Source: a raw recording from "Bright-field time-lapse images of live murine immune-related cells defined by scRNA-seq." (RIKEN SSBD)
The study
The depositors filmed single live mouse cells in bright field, then isolated each with an automated cell picker and profiled it by single-cell RNA sequencing, which assigned its type. One set covers three cell lines (T cell, leukemia, hematopoietic progenitor), apparently imaged as a mixture (inferred from the file name); another covers primary blood CD4+ T, CD8+ T and B cells.

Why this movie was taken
It is one of many recordings in a collection linking label-free images to sequencing-defined type, and was not chosen for any event. This cell was typed as hematopoietic progenitor line. Nikon Ti2-E inverted microscope, 20x objective, one focal plane, single greyscale panel; brightness is optical contrast and depends on focus, not a reporter. 30 frames, 1 min apart, 0 to 29 min. The field is a 32 x 32 µm crop, enlarged 4x from 100 x 100 px (0.08 µm per pixel as shown), with fixed contrast and no frames dropped or averaged. The crop appears re-centred on the cell in each frame (inferred), so travel across the dish cannot be read. Any other cell in view is of unknown type. No treatment or stimulus is recorded; medium, temperature and substrate are unknown.

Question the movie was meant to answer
No specific question is stated for this movie; what do the cell's outline, shape and internal texture look like over 29 min, and do they change?

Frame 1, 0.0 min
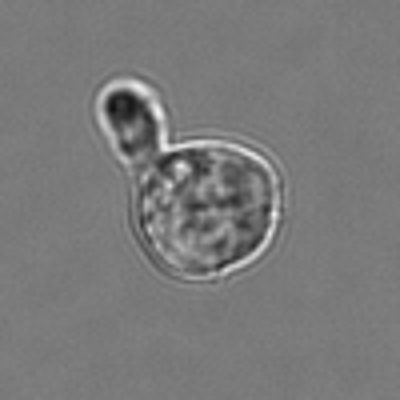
This is a single living mouse hematopoietic progenitor-line cell, a non-adherent blood precursor whose shape is set mainly by a contractile actomyosin cortex beneath the membrane. Cells of this kind usually have a large nucleus in a thin rim of cytoplasm. When leukocytes polarise, other work shows the nucleus shifting forward while the centrosome and many organelles gather toward a rear knob, the uropod. The recording applies no known stimulus. It asks how far outline and internal texture change unprompted over 29 min, in a cell later typed by its RNA.

The cell starts out strongly asymmetric: a rounded body about 11 µm across carries a single stout knob roughly 6 µm long, joined at a slight neck. The smooth, continuous body edge suggests an intact membrane under tension. Small refractile granules, probably vesicles or mitochondria, crowd the side next to the knob, while the coarser mottling that fills the rest is probably the nucleus with its chromatin clumps. That arrangement fits a uropod, although migrating human progenitors can also extend a magnupodium from the front pole [PMC4620509], so which end this is stays open. The knob's dense, structured contents argue against a fresh bleb, which typically begins as clear cytoplasm, but an attached small cell or apoptotic fragment remains possible. Whether the knob moves and reshapes together with the body should help separate these.

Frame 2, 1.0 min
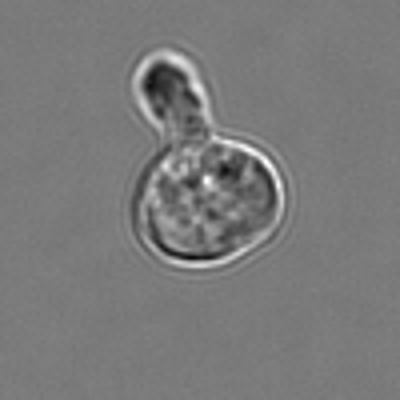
The cell keeps its polarity while the knob changes, which favours the knob being part of the cell. In one minute the knob swings roughly 20° around the body and lengthens slightly, to about 7 µm. Its neck broadens a little and shows textured contents with no visible boundary across it, as expected for continuous cytoplasm and less so for a neighbour or fragment stuck on outside. The refractile granules still cluster at the knob's base, so the organelle-rich pole has turned with it. Whole-cell rotation or tilt could explain this as well as active cortical movement, because a loosely held cell turns easily.

The body has also flattened into a broader oval, and its mottling has rearranged too much to follow single structures. Uneven actomyosin contraction probably squeezes the soft body and pushes some cytoplasm toward the knob, though a change in tilt or focus could contribute. A uropod remains the best reading, but forward migration cannot be tested here.

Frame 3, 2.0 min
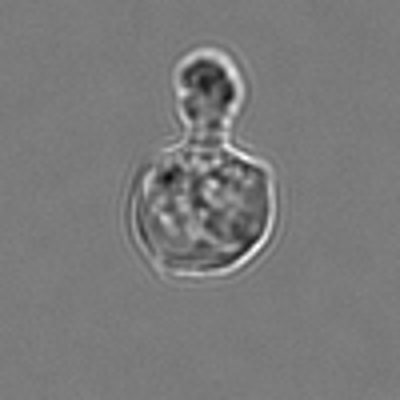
The cell keeps its body-and-knob polarity while its cortex reshapes, so the asymmetry is persistent but mechanically lively. The knob swings another 15-20° around the body and stays about 7 µm long, but its end is now rounder, set off by a more distinct neck about 3.5 µm wide. Stronger actomyosin contraction around the neck would do this, as in uropods of other leukocytes, though a turn of the cell could also expose it.

The body has lost its smooth oval for straighter flanks and blunt corners, which suggests uneven cortical tension or local attachment to the dish. The interior does not simply follow the knob's turn: the darkest patch now lies on the other side of the midline, if it is the same patch. Roll about the long axis, cytoplasmic streaming or focus could explain that. Faint bands now cross the neck, perhaps cortical folds or the overlapping body edge, so the earlier evidence for continuous cytoplasm is weaker.

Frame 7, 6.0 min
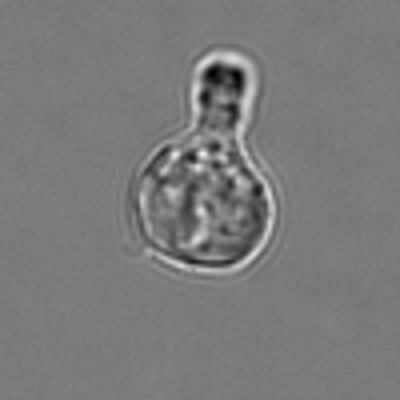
The cell keeps a single pole while its cortex is repeatedly remodelled, so polarity outlasts any one shape. The blunt body corners are gone within a minute, replaced by a rounder outline, which favours transient cortical tension over firm attachment at those points. At 3 min the knob loses its bright rim and about half its contrast while the body keeps its own, so the knob has probably tipped into the focal plane relative to the body. It then looks slim and bent, joined off-centre beside a granular shoulder. The body also jumps about 9 µm within the crop, leaving the knob at the centre, and is back a minute later; centring on the knob explains this better than travel.

The knob regains its rim and by 5 min is a stout column about 6-7 µm long. Uneven actomyosin contraction followed by cytoplasm flowing back into the knob could do this, though leaving the focal plane would also make it look broader.

By 6 min the abrupt neck has opened into a sloping shoulder, and refractile granules crowd its base with no clear boundary across it. This renews the case for continuous cytoplasm and an organelle-rich pole, although a sharp edge crossed the neck only a minute earlier. The knob has neither pinched off nor retracted, so these frames give no sign of completed division or fragment release.

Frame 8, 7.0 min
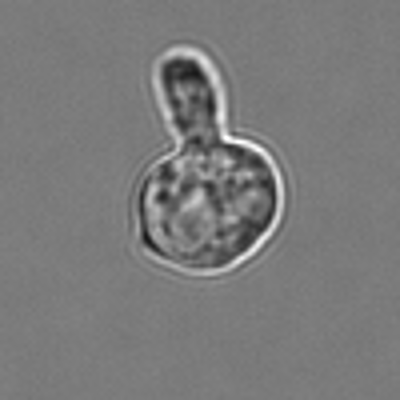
The cell re-forms a sharp neck within a minute, so the open shoulder at 6 min was a passing state. The sloping flank on one side of the knob's base has become an abrupt notch beside a fuller, rounded body, and the neck is about 3.5 µm wide. The knob looks longer and tapers toward its base like a club, but the cell gains only about half a micrometre end to end, so most of that apparent length is the deeper notch exposing more of the knob. Contraction of a ring of cortical actomyosin at the base probably squeezes cytoplasm both ways, into the knob and back into the body, although a roll of the cell could expose the notch too.

The knob leans about 20° the opposite way, bending at its base, yet keeps its dark tip. Mottled texture still runs through the neck without a clear dividing edge, which favours continuous cytoplasm. The granules beneath it look less crisp, perhaps dispersed or merely defocused, so organelle clustering is weaker evidence for a uropod here.

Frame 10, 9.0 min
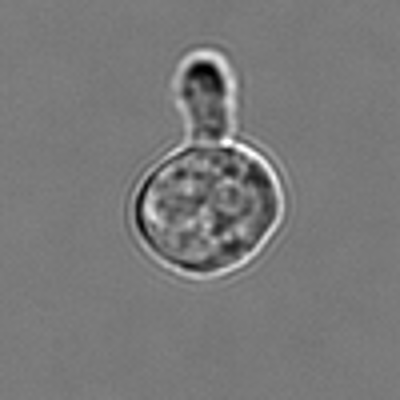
The cell gathers its knob into a round head and then draws it out into a slimmer column, one reversible change of shape in two minutes. At 8 min the head is bulbous and sits on sloping shoulders; at 9 min the knob is straighter and narrower. Its reach from the body falls by only about half a micrometre and then rises by just under one, while the whole cell stays close to 18.5 µm long, so redistribution of cytoplasm within the knob is better supported than real retraction. Cortical contraction moving along the knob could push cytoplasm into its tip and then let it spread back, though tipping relative to the focal plane would also alter its apparent shape.

A bright edge now crosses the knob's base and closes the body outline, where at 7 min texture ran through. Continuity is therefore less certain again. The body edge overlapping a tilted knob is the likeliest cause, but a tight constriction or a separate attached cell or fragment remains possible.

The body broadens into an oval, and a ring about 3 µm across, perhaps a vacuole or nucleolus, lies nearer the knob than a similar ring at 8 min. If it is the same structure, the body rolled or its contents streamed.

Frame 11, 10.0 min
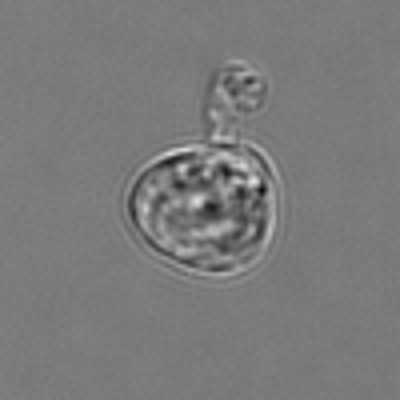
The cell's knob tips into focus relative to the body and shows itself as a hooked, slender stalk about 2-2.5 µm wide, carrying a rounded, granule-filled head about 3.5 µm across that leans to one side. Its bright rim and dark cap vanish together while the body keeps its contrast, just as at 3 min, when the knob also looked slim and bent. Part of the change from straight column to stalk is therefore probably a clearer view of the same projection. Constriction of the stalk's actomyosin cortex could add to it by pushing cytoplasm and organelles into the head, with uneven tension bending it. The dark tip noted at 7 min was probably largely optical and not a dependable structural landmark.

Several small bodies, perhaps vesicles or mitochondria, now show in the head, and coarse granules again crowd the body below the stalk, which fits an organelle-rich pole. Yet a bright band with a dark line beneath still crosses the base, so an attached cell or fragment is not excluded.

The body skews from an oval to an egg shape and the ring is no longer recognisable, consistent with roll, streaming or refocusing.

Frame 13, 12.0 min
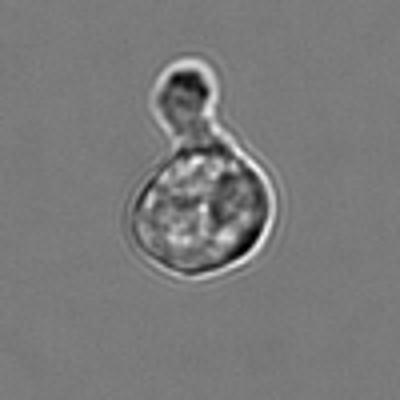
The cell's knob shortens to a bud and then extends again, so it is still being remodelled or reoriented and not drawn out toward separation. At 11 min the slender stalk is gone and the head sits as a rounded bud, about 4.5 µm long, on a raised shoulder of the body. By 12 min it is about 6.5 µm long again, leaning opposite to the earlier hook and tapering to a neck about 3 µm wide. Cytoplasm driven through the neck by shifting cortical contraction could do this. The bud is also the darkest, most brightly rimmed view of the knob so far, straight after its palest, so tipping steeply out of the focal plane would foreshorten it and explains the bud at least as well as retraction.

The outer contour now runs smoothly from body to knob along one flank, which makes continuous membrane more likely than an attached fragment. A dark band still crosses the base at 12 min, perhaps a cortical fold or an overlapping edge, so this is not proof.

The body goes from an egg shape, through a one-sided notch beside the bud, to a narrower teardrop, consistent with uneven cortical tension or roll. Its mottling cannot be tracked between frames.

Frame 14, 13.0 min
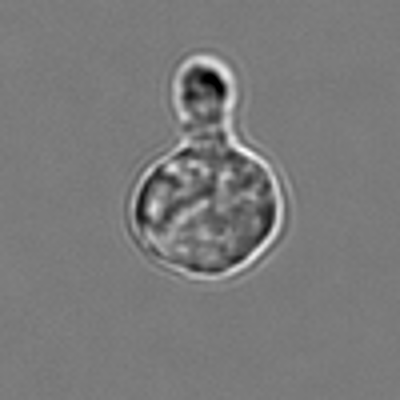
The cell swings its knob back into line with the body while keeping its length near 7 µm, so this minute brings reorientation more than extension or retraction. The lean of 12 min is gone. The head is slightly slimmer, the neck remains a little over 3 µm wide, and the one-sided slope at its base has become two nearly matched shoulders on a rounder body. Cortical tension evening out around the base would straighten the knob this way, though a roll of the whole cell would look similar.

The dark band that closed the base has broken up, leaving grey texture through its middle and outer contours that curve from body into knob on both sides. That supports continuous cytoplasm. Fine transverse bands still cross the neck, probably cortical wrinkles or overlapping edges, so an attached fragment is less likely but not excluded.

Paired dark and light streaks, about 3-4 µm long, now cross the body, perhaps a nuclear fold or elongated organelles. They have no clear counterpart at 12 min, so roll or refocusing may simply have exposed them.

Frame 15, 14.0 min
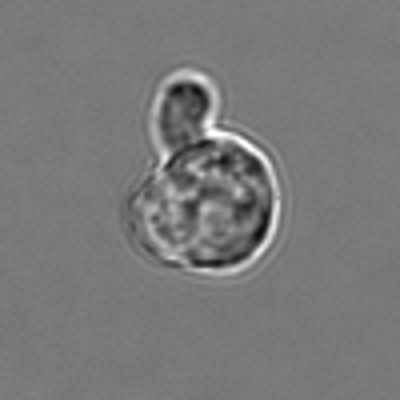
The cell shows a low-contrast margin along the flank about a quarter-turn from the knob, the first clear sign of a second thin region at its edge. Some 7 µm of edge loses its bright rim, and a bright arc lies up to about 2 µm inside the faint, irregular outline. That fits a thin sheet, perhaps a lamellipodium or ruffle built by actin polymerisation; a bleb would usually look smoother and rounder. The body is no wider across this flank than a minute earlier, however, so outward growth is not shown. The dense, granular contents may have drawn back from an edge already there, or roll or refocusing may have exposed a thin margin.

The knob shortens to about 6 µm and leans toward this flank. Its neck is gone, leaving a broad base with a sharp notch on the opposite side, perhaps because local cortical contraction relaxed. A dark arc across the base again completes the body's curve, probably an overlapping edge, so continuity is less clear than at 13 min. If the sheet is a leading edge, its sideways position fits poorly with a simple front-to-uropod axis. The streaks have disappeared, favouring transient exposure over a stable structure.

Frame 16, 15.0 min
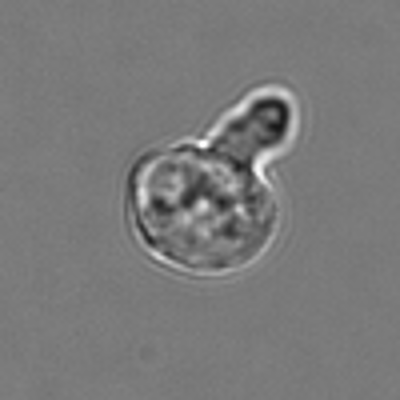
The cell reorients its knob by nearly 50° around the body in one minute, the largest swing so far, and the rest of the cell largely turns with it. The pale margin of 14 min is now a narrow, low-contrast border under 1 µm wide, still backed by a bright inner arc, on the flank away from the knob. It has shifted the same way by a similar angle, and the body's longer axis has turned too, so turning of the whole cell probably explains most of the swing, with cortical remodelling added. The knob is about 6-6.5 µm long and regains a swollen head.

The border's smooth edge suggests that a thin sheet retracted or that the dense contents refilled the margin, so a sustained leading edge looks less likely. The flank beneath the knob has meanwhile lost its strong bright rim, so roll or tilt contributes too. A dark arc persists across the knob's base, leaving continuity there unresolved.

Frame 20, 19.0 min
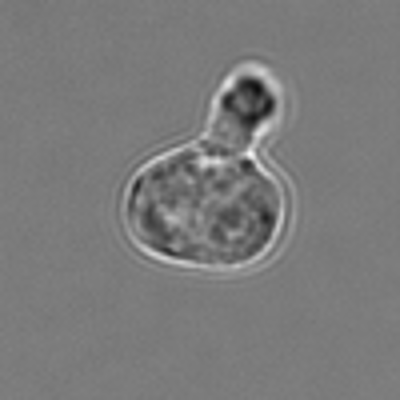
The cell stretches along its knob axis and then rounds up again, a reversible cycle over four minutes. By 16 min it reaches about 19 µm end to end, up from about 17 µm. The body tapers into a granule-packed shoulder and has an angular corner on one flank, which is gone by 17 min. Cortical contraction probably squeezed cytoplasm toward the knob.

At 17 min both outlines and granular texture run unbroken from body into knob, the best evidence so far that the knob belongs to the cell. By 18 min a deep notch cuts one side and a bright line sits beneath the head; by 19 min a similar line crosses the base. The shifting line suggests a fold, constriction or edge overlap more than a fixed boundary. The body is now about 12.5 by 9 µm, with a straight knob of 6-7 µm and a pale neck; roll contributes.

The thin border lay roughly opposite the knob at 16-18 min, weakening my 14 min objection to a front-uropod axis, but it has faded by 19 min.

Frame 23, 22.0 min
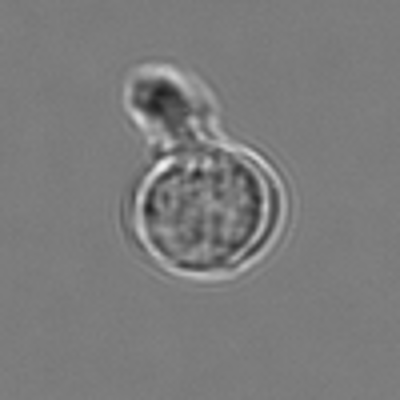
The cell rounds up its dense body while a thin, paler margin reappears around it, first on one flank and then on the other. The body goes from an oval through an angular teardrop at 20 min to a nearly circular core about 10 µm across, as expected if cortical tension evens out. A double outline shows on both flanks at 20 min and mainly on the flank away from the knob at 21 min. By 22 min a smooth, clear crescent just over 1 µm wide lies on the opposite flank. A margin that changes sides in a minute fits an organelle-poor cytoplasmic rim seen around a shifting or rolling dense core, or two body edges at different heights. Membrane lifted from the cortex as a broad bleb remains possible at 22 min.

At 20 min the knob dims for a third time while the body does not, so it has again tipped into focus; its head then carries a faint angular flap, perhaps a brief ruffle. The flap's point is gone a minute later, but a pale margin stays along that side of the knob and by 22 min runs into the crescent's outer edge. That supports one shared membrane, although bands still cross the base. The knob barely turns until 21 min, then swings about 40° in one minute, probably partly by whole-cell roll.

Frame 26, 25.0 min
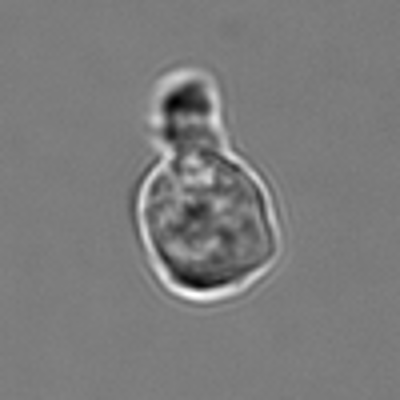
The cell loses its clear crescent within two minutes while keeping its knob. By 23 min the crescent is a short inner arc inside a blunt point on the flank, and by 24 min textured cytoplasm nearly reaches that edge, with only faint lines parallel to it. Blebs in other cells commonly retract over one to two minutes as actomyosin reassembles beneath the membrane [PMC4632591], so the timing allows a bleb. It does not single one out, because roll of a dense core inside a thin rim would hide the crescent just as quickly, and similar pale margins came and went on other flanks minutes before.

The 24 min frame gives strong evidence that the knob is part of the cell: both outlines curve into it without a break, and refractile granules run through a neck about 4 µm wide. The dark cap vanishes there and returns by 25 min, confirming it as a focus effect. The knob swings about 40° and back over those last two minutes, probably whole-cell turning plus cortical bending.

By 25 min the body tapers toward the knob, with bright granules at its base and a new corner on the far flank, probably from uneven cortical tension.

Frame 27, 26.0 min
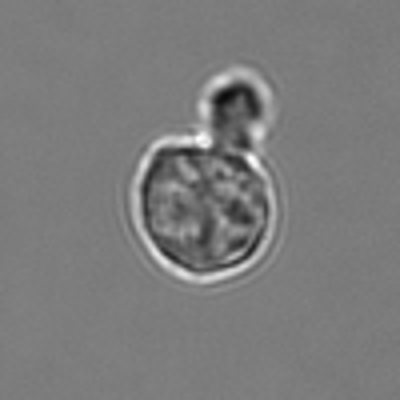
The cell rounds up and pinches the knob's base again within a minute, so the tapered shape at 25 min was another passing state. The sloping shoulder becomes a flat shelf meeting the knob at a nearly square notch, the far-flank corner smooths away, and the body settles to about 11 µm across. More even body tension, with stronger actomyosin contraction at a neck about 3-3.5 µm wide, would do this. The knob shifts nearly 30° around the body while its own axis turns less than 20°, and it looks shorter, at about 6 µm, so bending at the base, roll and tilt probably all contribute.

The bright granule cluster at the base is gone, replaced by scattered mottling and dark clefts, perhaps nuclear folds. Organelle clustering here is therefore intermittent or depends on view and focus. Grey texture still enters part of the neck, though a faint line crosses its base. A short bright arc inside the flank opposite the knob could be a remnant of the former corner, a fold or a thin rim; no clear new bleb lies outside it.

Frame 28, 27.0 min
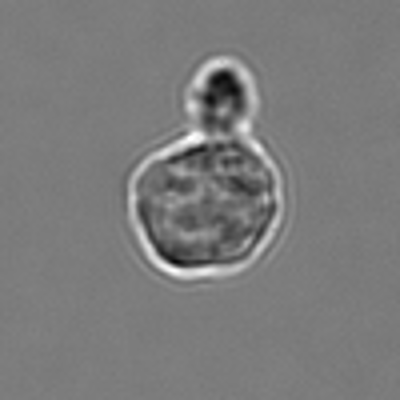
The cell trades its even rounding for a broader, more angular body, so the settled shape at 26 min lasted no more than a minute. The body widens from about 11.5 to 12 µm, with blunt corners on both flanks and a flattened far side, probably from uneven cortical tension. The flat shelf beside the knob tilts into a sloping shoulder that nearly matches the other side, and the knob swings only about 10° toward the body's midline while staying near 6.5 µm long. Tension evening out around the base would centre it this way, though a slight roll would too.

The neck narrows slightly, to about 3 µm, and a pale line with a beaded dark row beneath it now crosses the base. After the open neck at 24 min, a fold, constriction or overlapping edge is likelier than a true boundary.

The dark clefts give way to finer, fainter mottling, which weakens my reading of them as nuclear folds; roll or focus could equally explain the change. The short arc inside the flank persists faintly, with no bleb outside it.

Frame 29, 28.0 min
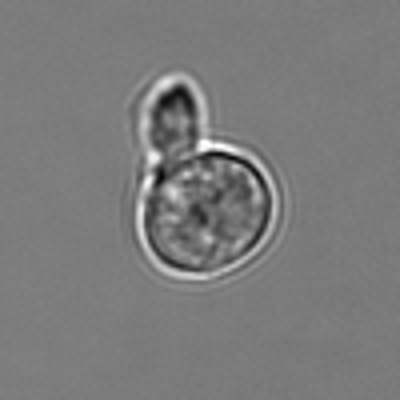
The cell rounds up again, and the knob's base shifts about 30° around the body while the knob's own long axis hardly turns. Rigid turning of the whole cell in the focal plane would rotate both together, so the knob must also be bending at its base, unless a roll out of the plane mimics this. Uneven actomyosin tension around the neck would produce such a hinge. The knob now runs almost straight on from one flank and meets the body at a sharp notch on the other, while its head becomes slimmer and reaches about 6.5-7 µm.

The blunt corners disappear as the body settles to about 11 µm across, consistent with tension evening out again. The beaded row across the base has opened into a partial edge that fades into grey neck texture, supporting a fold or overlap. Bright granules gather again on the knob side, though some lie elsewhere, and coarser mottling replaces the fine texture. This could reflect roll or refocusing as easily as organelle movement.

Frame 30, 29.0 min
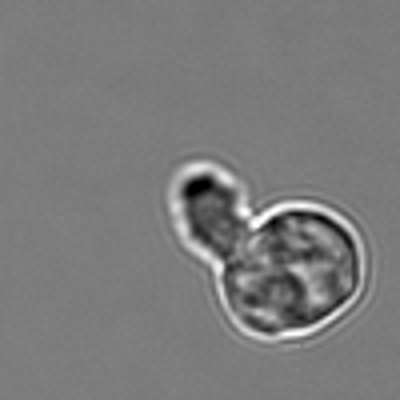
The cell turns and carries its knob round with it while the neck between them opens. The knob's attachment swings about 30° around the body and its axis turns roughly 25° the same way, so whole-cell turning explains most of this step, unlike the hinge at 28 min. The body also lies about 8.5 µm from its usual place in the crop, but the knob now sits at the crop's centre, as it did at 3 min before the body was centred again. Centring on the knob explains the shift, so it is no evidence that the cell moved body-first. Without travel to show which end leads, the knob could be a rear uropod or a front pole.

The partial edge at the base has given way to granular texture through a neck broadened to roughly 4 µm, as if the constricting cortex relaxed. This again supports continuous cytoplasm, while the strengthened dark cap shows that tilt or focus also changed. A dark ring about 3 µm across appears inside, perhaps a vacuole or nucleolus, but cannot be matched to the earlier rings.

Over 29 min the cell repeatedly remodels its outline while the knob persists, neither fully retracting nor separating.

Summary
This hematopoietic progenitor-line cell keeps one dominant pole, a knob that appears 4.5 to nearly 8 µm long on a body about 11 µm across, while its outline keeps changing. A contractile actomyosin cortex probably drives this: uneven tension squeezes the soft body, tightens or relaxes the knob's neck and moves cytoplasm between them. Neither the cortex nor flow is labelled, and roll, tilt and focus contribute to many changes.

The neck opens at 6 min and is sharp again by 7 min. At 3, 10 and 20 min the knob loses about half its contrast or more while the body does not, so it probably tips into the focal plane; it then looks slim, bent or hooked. At 11 min it is a short, dark bud, perhaps foreshortened, and at 12 min longer again. A thin, pale margin shows on one flank at 14 min, without widening the body, and narrows by 15 min. The cell stretches from about 17 to 19 µm at 16 min, then rounds up. Pale margins return on changing flanks at 20-22 min, and a clear crescent at 22 min is gone by 24 min. The body's jumps within the crop at 3 and 29 min put the knob at its centre, so they reflect centring and not migration.

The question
The movie answers the outline question clearly and the texture question only partly. The cell has a smooth-edged body, round to oval, teardrop or angular, with one persistent knob (0, 7, 14, 25 and 29 min). Its outline changes within single minutes (6-7, 14-15, 25-26 min), yet returns to similar forms with no clear lasting trend. The interior is mottled and granular, with refractile granules often near the knob (0, 6, 25 min). Its texture changes in nearly every frame, and its contrast falls by about a fifth at 19-27 min and recovers by 28-29 min, but one focal plane cannot separate moving organelles from roll or refocusing. Among other cells typed to the same line, one carries a broad granular lobe and another shows no lasting knob, so the knob is not a fixed feature of the line, and nothing here shows that these features are specific to progenitors.

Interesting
1. The knob persists while its neck repeatedly tightens and opens. I am fairly confident that it belongs to the cell (17 and 24 min), but less sure what it is. A stable uropod-like rear pole would fit, yet human progenitors also extend a magnupodium from the front [PMC4620509], and a stalled division remnant is possible. Labelling membrane, DNA, centrosome and CD44 or moesin, which mark the uropod of human progenitors [PMC2794375], together with travel recorded across the dish, would test this. Myosin inhibition would test whether the neck depends on contraction.

2. The clear crescent at 22 min disappears within two minutes, a time that blebs can take to retract [PMC4632591]. My confidence in a bleb is low: pale margins appear on other flanks just before, and another cell of this line keeps a similar double outline for many minutes, so a thin rim around a rolling dense core is at least as likely. Membrane and F-actin reporters filmed every few seconds in 3D should show whether membrane lifts before cortex reassembles.

3. The knob swings by nearly 50° in a minute, sometimes with the body (15, 29 min) and once apparently hinging at its base (28 min), and it also tips in and out of focus. Active bending is plausible but uncertain. 3D imaging with nuclear and surface landmarks, with and without myosin inhibition, could separate it from passive turning.

